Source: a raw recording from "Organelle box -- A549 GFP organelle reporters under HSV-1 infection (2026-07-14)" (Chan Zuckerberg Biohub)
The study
Live A549 human lung adenocarcinoma cells, each well carrying one GFP-tagged organelle marker, are left uninfected or infected with mCherry-tagged herpes simplex virus 1 (HSV-1) and imaged on a spinning-disk confocal every 3 h.

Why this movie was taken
It is one of 32 infected fields (wells C4, D4) filmed with this marker, alongside 18 uninfected fields (A4, B4), in a survey of organelles under infection; nobody chose it for what it shows. Virus was added at MOI 3. Four panels show one field: top left, GFP-tagged MAP1LC3B (autophagosome marker), maximum projection that may not span the cells' whole depth; top right, label-free phase, one plane; bottom left, viral mCherry, which reports infected cells, one plane; bottom right, Hoechst (DNA), one plane. Seven frames, at 0, 3, 6, 9, 12, 15 and 18 h after virus addition; 0.351 µm per pixel. Fluorescence is reduced in size, with fixed contrast and gamma 0.7; the brightest parts can saturate. Bleaching, drift and focus are uncorrected. Cells can move, divide or detach unseen between frames.

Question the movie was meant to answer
Do the MAP1LC3B signal, cell shape, viral mCherry and nuclear DNA stain change after virus is added, and if so when and in which cells?

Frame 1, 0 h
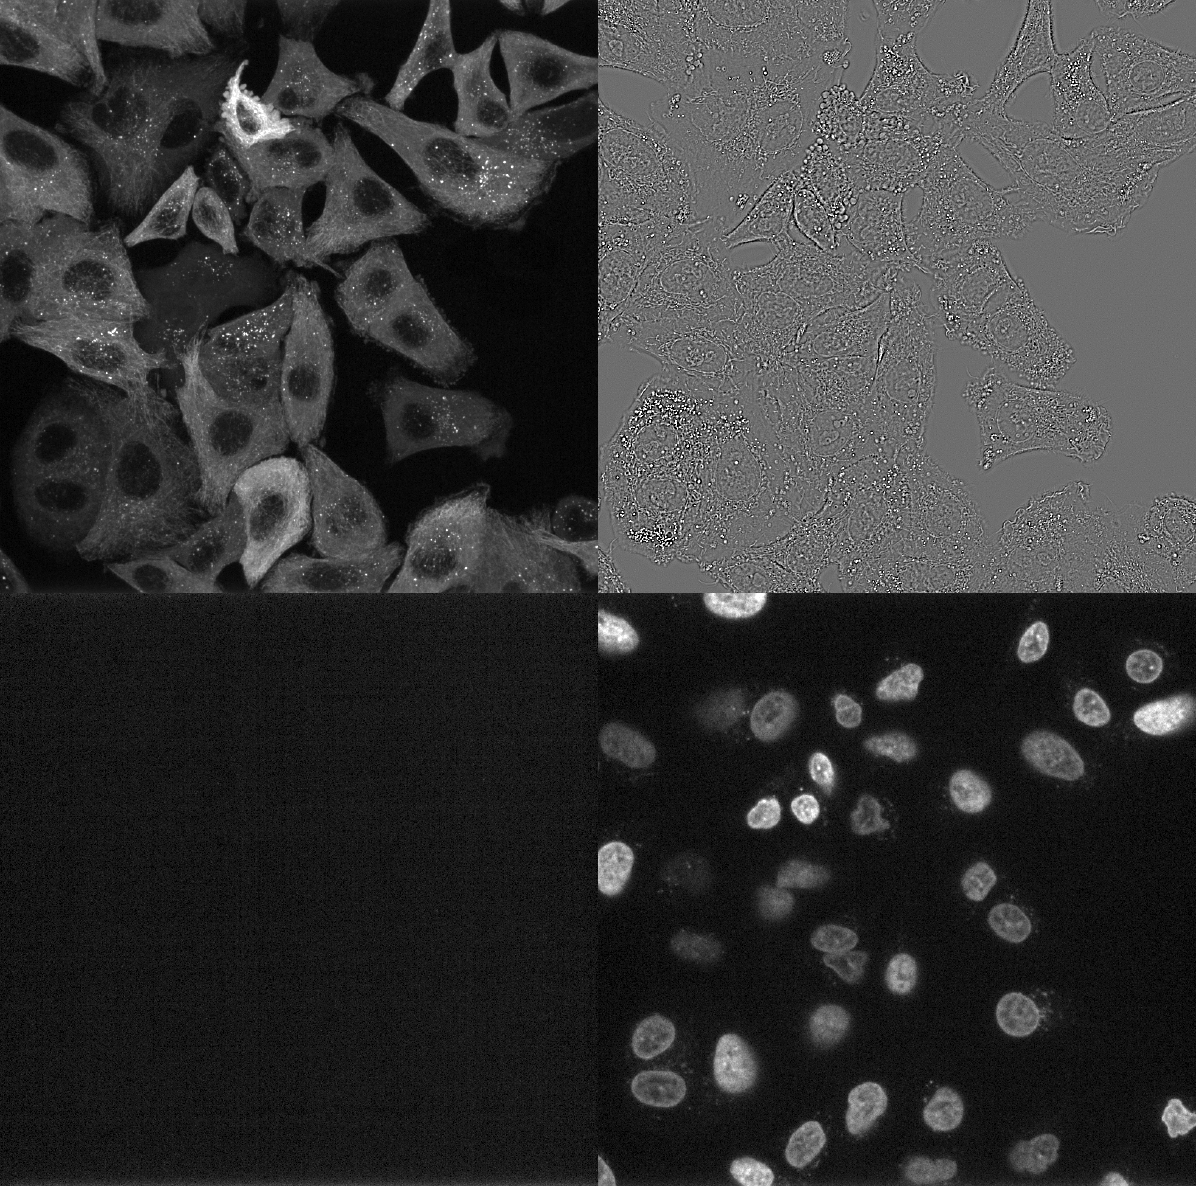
These A549 cells are spread epithelial-type tumour cells in a patchy sheet, and their GFP-MAP1LC3B reports autophagy. LC3B normally sits in the cytosol until its lipidated form is anchored to growing autophagosomes, which appear as puncta before they fuse with lysosomes. HSV-1 enters, delivers its genome to the nucleus and makes its DNA and capsids there. In other work its ICP34.5 protein restrains autophagy by binding Beclin 1, while other studies find induction or little net change, depending on cell type and dose (PMC4403807), so infection could move LC3B either way; puncta alone cannot separate faster formation from slower clearance.

At 0 h the cells show no detectable viral expression: the mCherry panel holds only background, as expected before viral genes have been expressed, though it cannot show whether virions have already bound. Most cells carry diffuse cytoplasmic LC3B with darker nuclei, and several hold many puncta, so basal autophagy already differs between neighbours. Overall brightness also varies, probably through reporter expression. Faint fibrous LC3B in some cells may be microtubule association. Nuclei are mostly smooth ovals with textured chromatin, and at least one cell looks binucleate. A contracted, blebbed, very bright cell lies near a few small, intensely Hoechst-stained nuclei; it looks stressed, but uninfected fields also hold bright, blebbed cells, so this is probably baseline variation rather than death.

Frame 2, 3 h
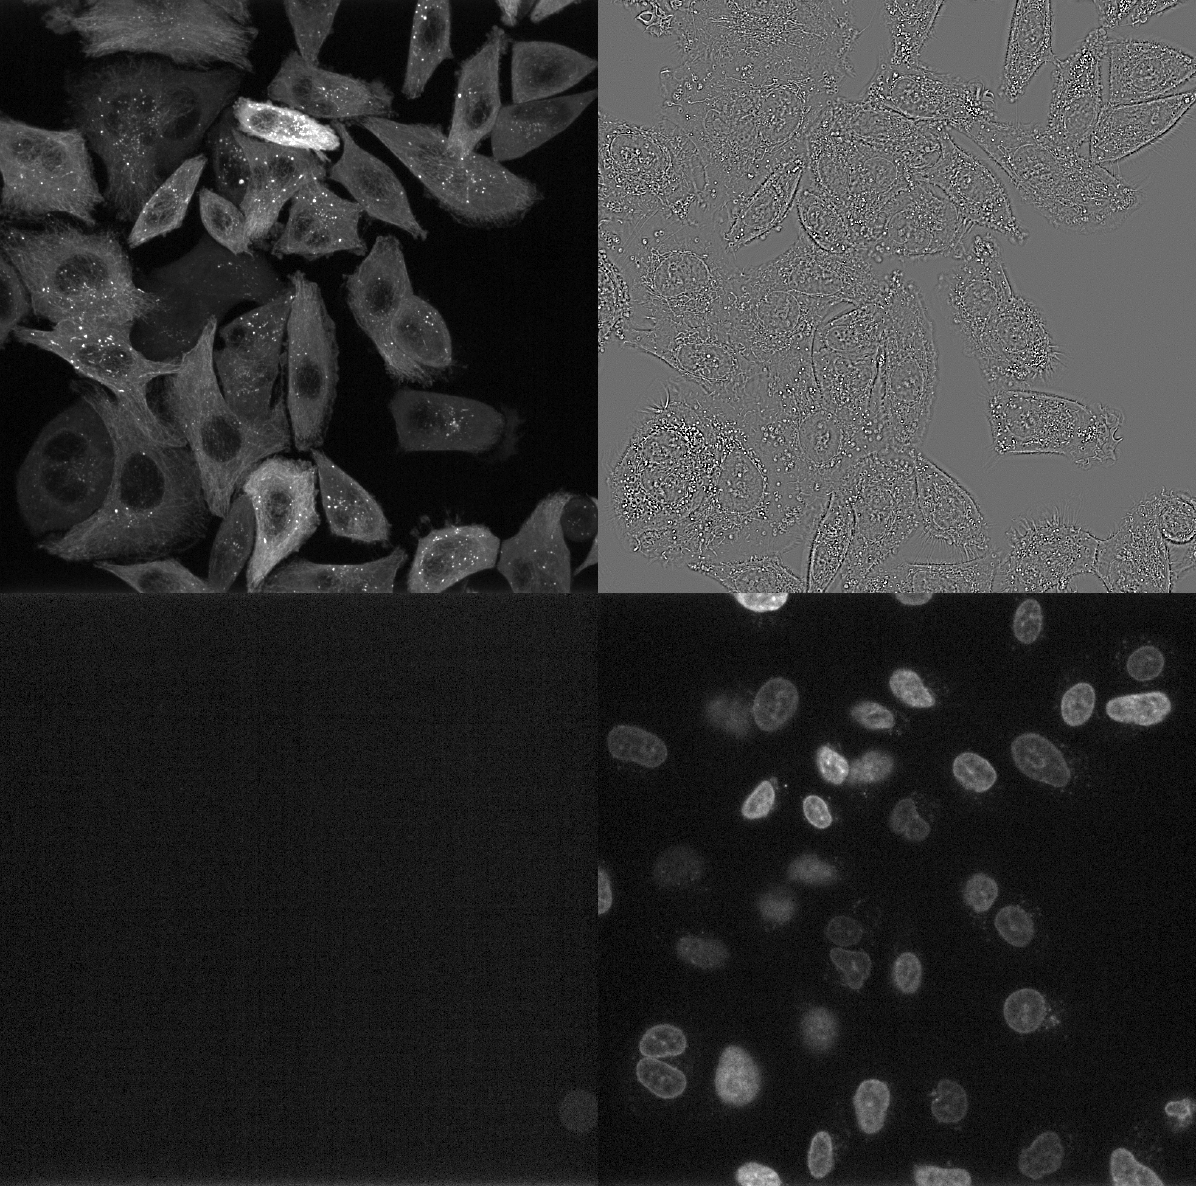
Infected cells are beginning to change before viral expression can be detected in most of them. They pull in their edges: the area they cover falls by about 9%, whereas in two uninfected fields cells spread and cover more ground over the same interval. This retraction is probably an early effect of virus entry or of the first viral proteins. The very bright, blebbed cell is now smooth and elongated with an oval nucleus, and its neighbours with small, intense nuclei remain intact.

One small, round body at the lower right edge now holds faint, diffuse mCherry. It was already rounded, with a compact, irregular nucleus, at 0 h, so its shape cannot be blamed on infection. Early viral expression is possible, but so is autofluorescence from a damaged cell; later frames must decide.

Hoechst is dimmer in many nuclei, and their stain has shifted slightly from the interior toward the rim, although chromatin texture persists. Uninfected nuclei imaged the same way show neither change, so bleaching alone is unlikely; chromatin may already be reorganising, with focus and cell flattening as remaining cautions. LC3B puncta still vary between neighbours, a few cells near the lower edge showing more, without a field-wide increase.

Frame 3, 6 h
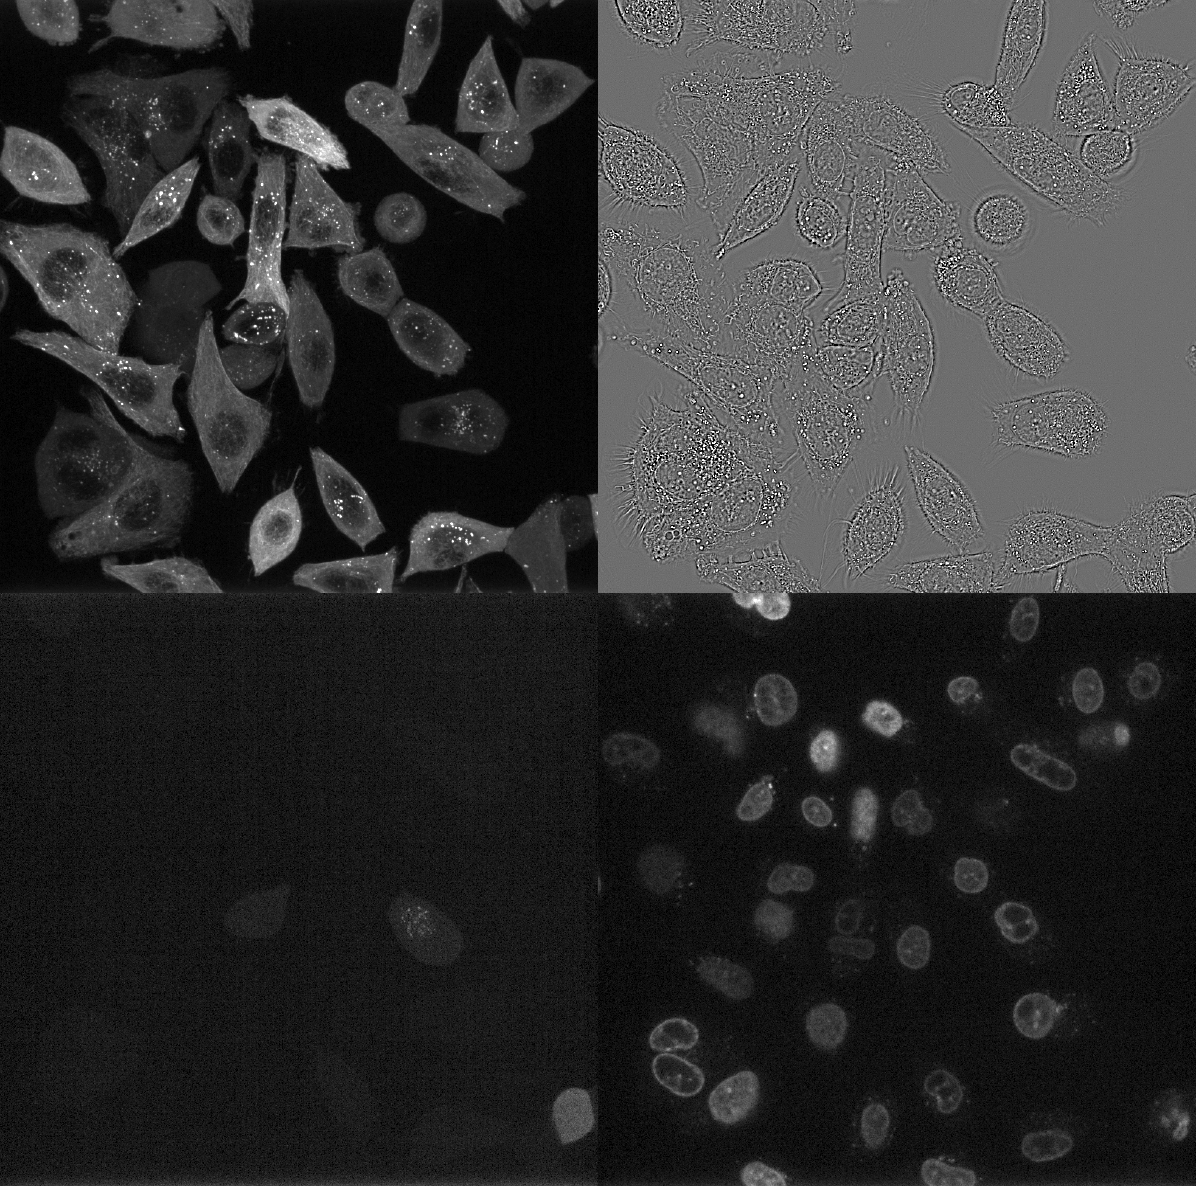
Infection is now visible in individual cells, at very different levels. The cell at the lower right edge has gained mCherry strongly, so viral expression is now likelier than the autofluorescence considered at 3 h. Two more are clearly positive: one of the adjoining pair at centre right, and a small oval cell packed with large LC3B puncta. About half a dozen others, including the large binucleate cell at lower left, are only just above background. In the pair cell, mCherry dots lie over a nucleus whose Hoechst has moved to the rim and a central band, and the binucleate cell's nuclei are also rimmed. This fits viral replication compartments displacing chromatin, as described in other HSV-1 work (PMC6832731); the dots may be assembling viral particles if the tag is on a structural protein.

Many cells without clear mCherry have also retracted, opening gaps; the area covered is about a quarter below 0 h, while uninfected cells keep spreading. They are therefore probably infected but below mCherry detection.

LC3B puncta are larger or brighter in many cells, while the fibrous pattern has faded in several. Summed puncta signal rises by about a third since 3 h with no more cells present, whereas it falls in uninfected fields, so LC3B-positive structures are probably accumulating and not merely being concentrated by retraction.

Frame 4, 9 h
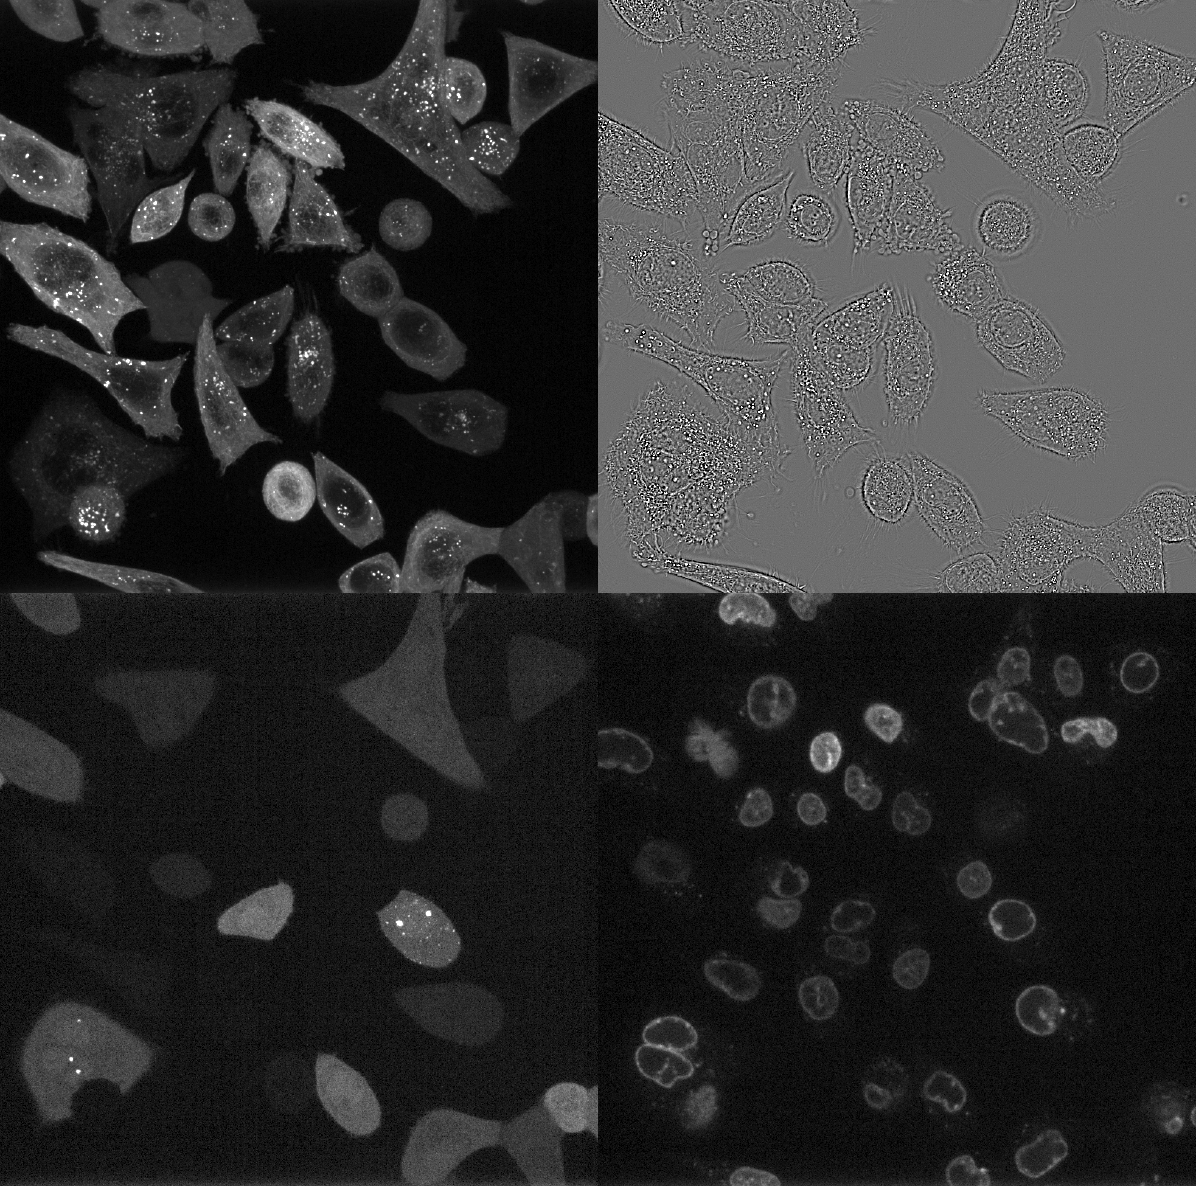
Infection has moved into widespread viral gene expression: about half the cells, roughly 18, now carry mCherry at very different levels, so they are progressing out of step. The centre-right pair cell now has a few large mCherry spots inside its nucleus, together with many fine dots spread through the cell and along its border, and its Hoechst is confined to a thin nuclear rim, consistent with expanding replication compartments. The large binucleate cell also has discrete spots over its rimmed nuclei.

At upper right, three neighbours have probably fused: one mCherry-positive body now spans their positions, with three nuclei drawn together. Viral glycoproteins at the cell surface can drive such fusion, though close overlap remains possible.

LC3B does not simply follow mCherry. The pair cell has lost most of its puncta signal and the bright oval cell about half, perhaps through viral restraint of autophagy, whereas the fused body and a strongly positive spindle cell keep theirs. Two elongated central cells without clear mCherry have gained many puncta, and a cell at lower left with little or no mCherry has rounded up around large ones. Early infection is a likely explanation, with stress a possible contributor.

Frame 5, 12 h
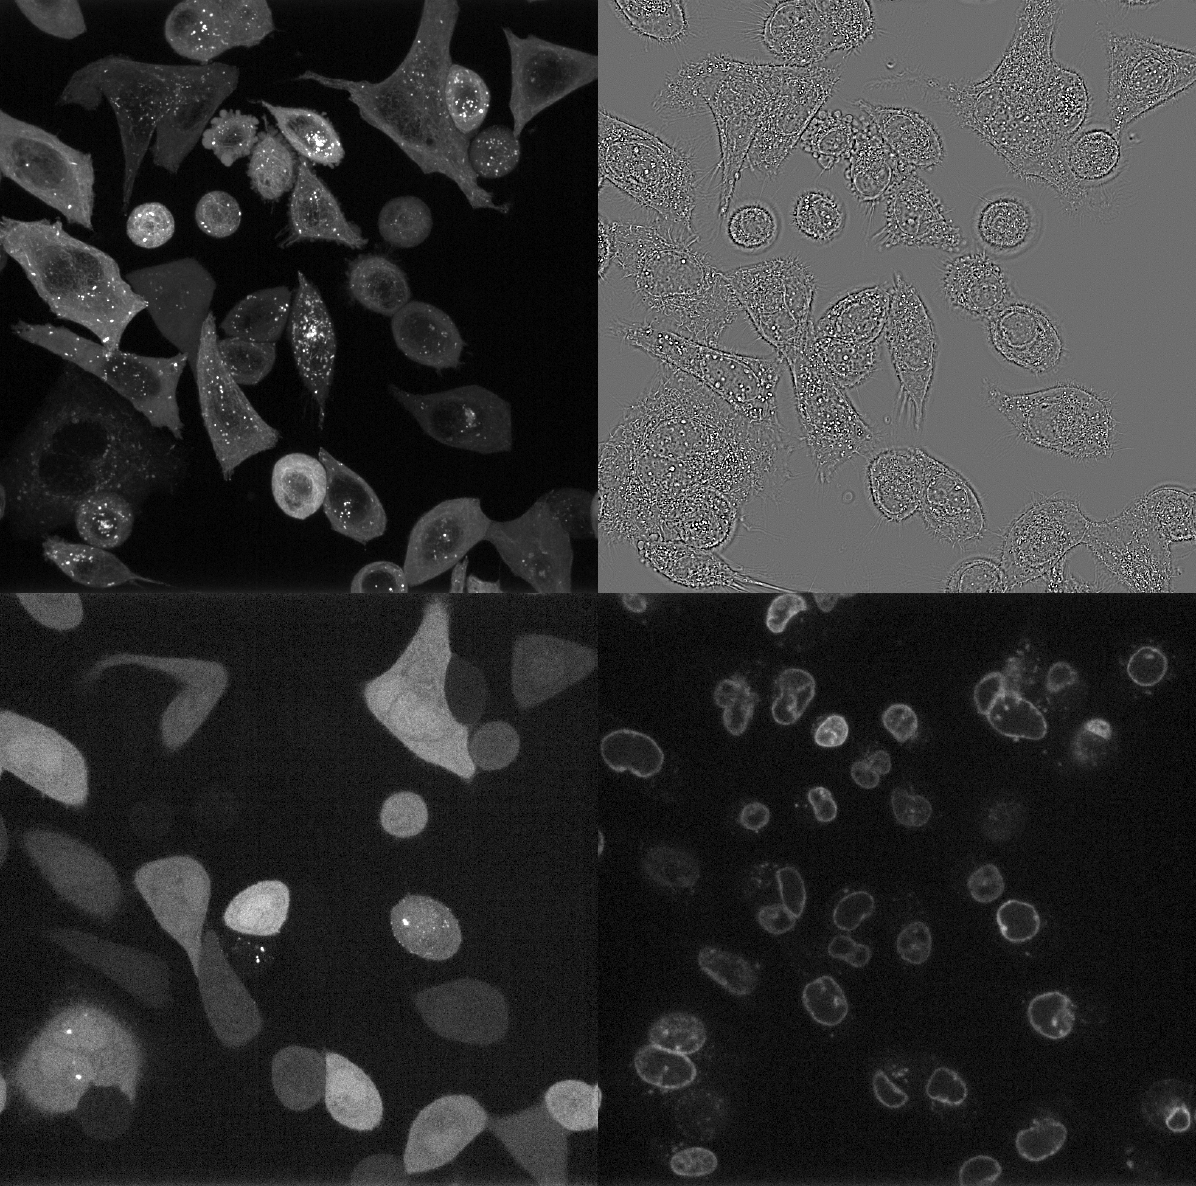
Viral gene expression has spread to most cells and deepened in those already positive, with neighbours still out of step. mCherry rises strongly in the fused body and the bright oval central cell. It now appears in the round cell full of large LC3B puncta at lower left and in one of the two puncta-rich elongated cells, supporting early infection there at 9 h; the other elongated cell has more puncta but still no clear mCherry.

A second fusion has probably occurred left of centre. At 9 h mCherry filled only the upper of two dim, touching cells and stopped sharply at the lower one; now it fills a single pear-shaped body around both nuclei, as if the two cytoplasms have mixed, although independent expression in the lower cell is not excluded.

The cell below the bright oval one shows mCherry dots over its nucleus with almost no diffuse signal, repeating the pair cell's early pattern. The pair cell keeps large nuclear spots and fine dots near its edge; the latter may be particles moving outward.

The fused upper-right body and the large cell at left have lost many bright LC3B puncta, consistent with viral restraint of autophagy, although faster clearance would look similar. Rim-confined Hoechst now marks about half the measurable nuclei. One spindle cell has rounded up with barely detectable mCherry, so rounding does not require strong viral expression.

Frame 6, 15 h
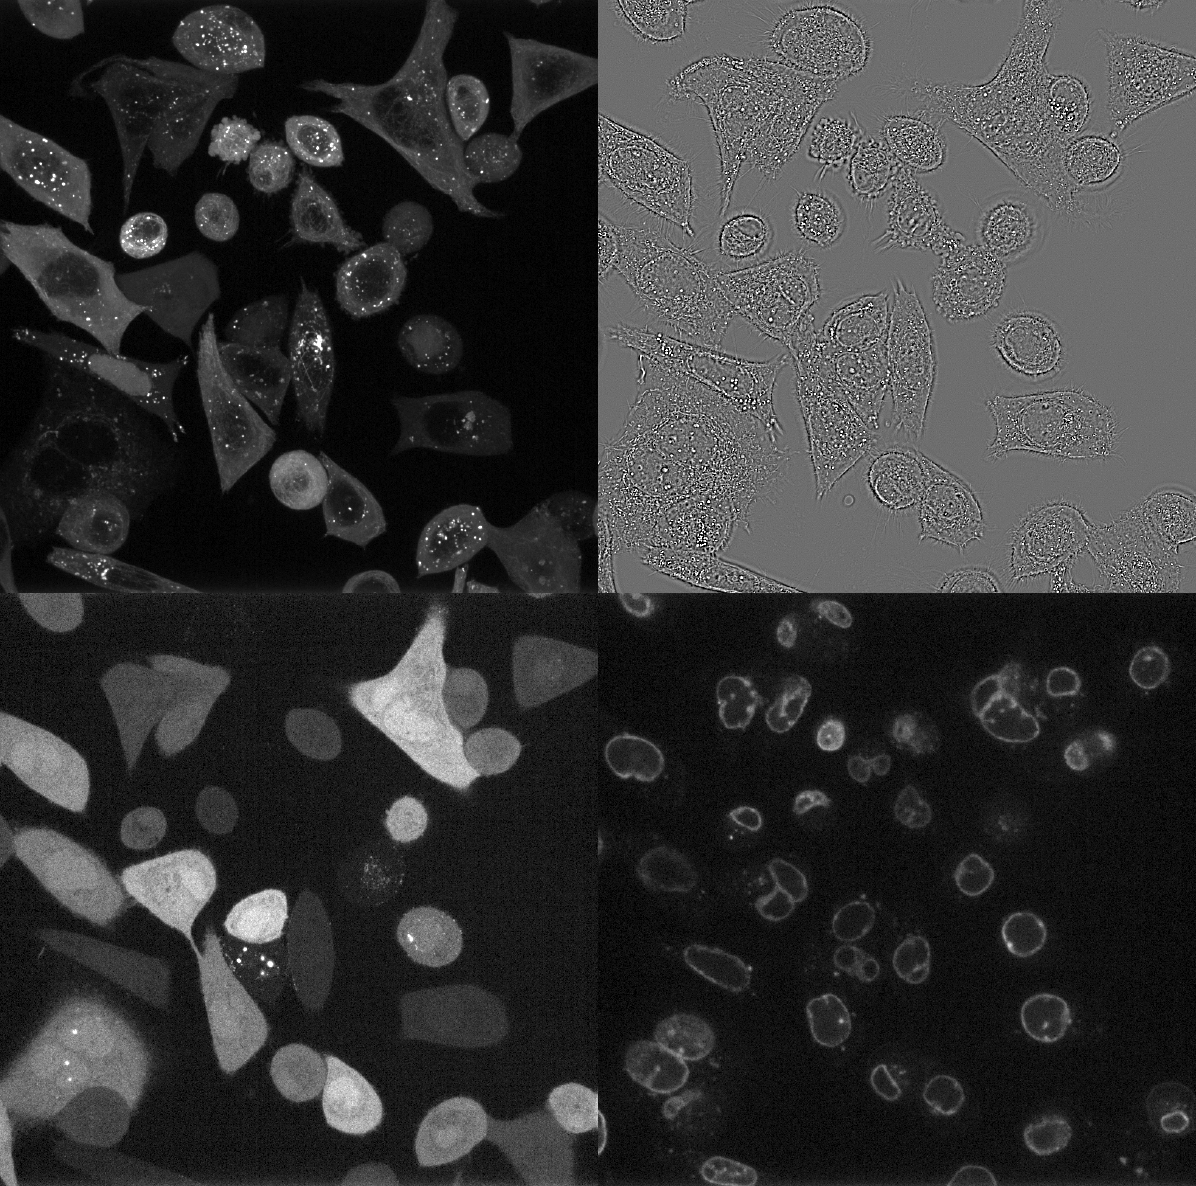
Viral gene expression is now reaching most of the late cells while earlier ones keep accumulating product. Diffuse mCherry appears in the second puncta-rich elongated cell, the other member of the upper-left pair and an oval upper-central cell, and rises in two small round cells nearby.

The pair cell's partner instead shows fine mCherry dots over its nucleus with little diffuse signal, its Hoechst has become rim-weighted, and it has gained many large LC3B puncta. At the top, two touching cells have become one rounded, puncta-rich body containing two nuclei, probably by fusion, and very faint mCherry dots now lie over both nuclei. The cell below the bright oval one has larger spots plus dots along its border. Most diffuse-positive cells never showed dots at these time points, so dots look less like a stage every infected cell passes through.

LC3B diverges among mCherry-positive cells: the large left cell has lost more puncta, whereas the left-edge cell and one near the lower right have gained large ones. Viral restraint of autophagy therefore cannot be the whole explanation; blocked clearance or non-canonical LC3 lipidation could contribute. In a weakly positive elongated cell at left and in the strongly positive pair cell, LC3B has filled the nucleus while the surrounding cytoplasm dimmed. This fits redistribution of the soluble form rather than cytoplasm projected over the nucleus.

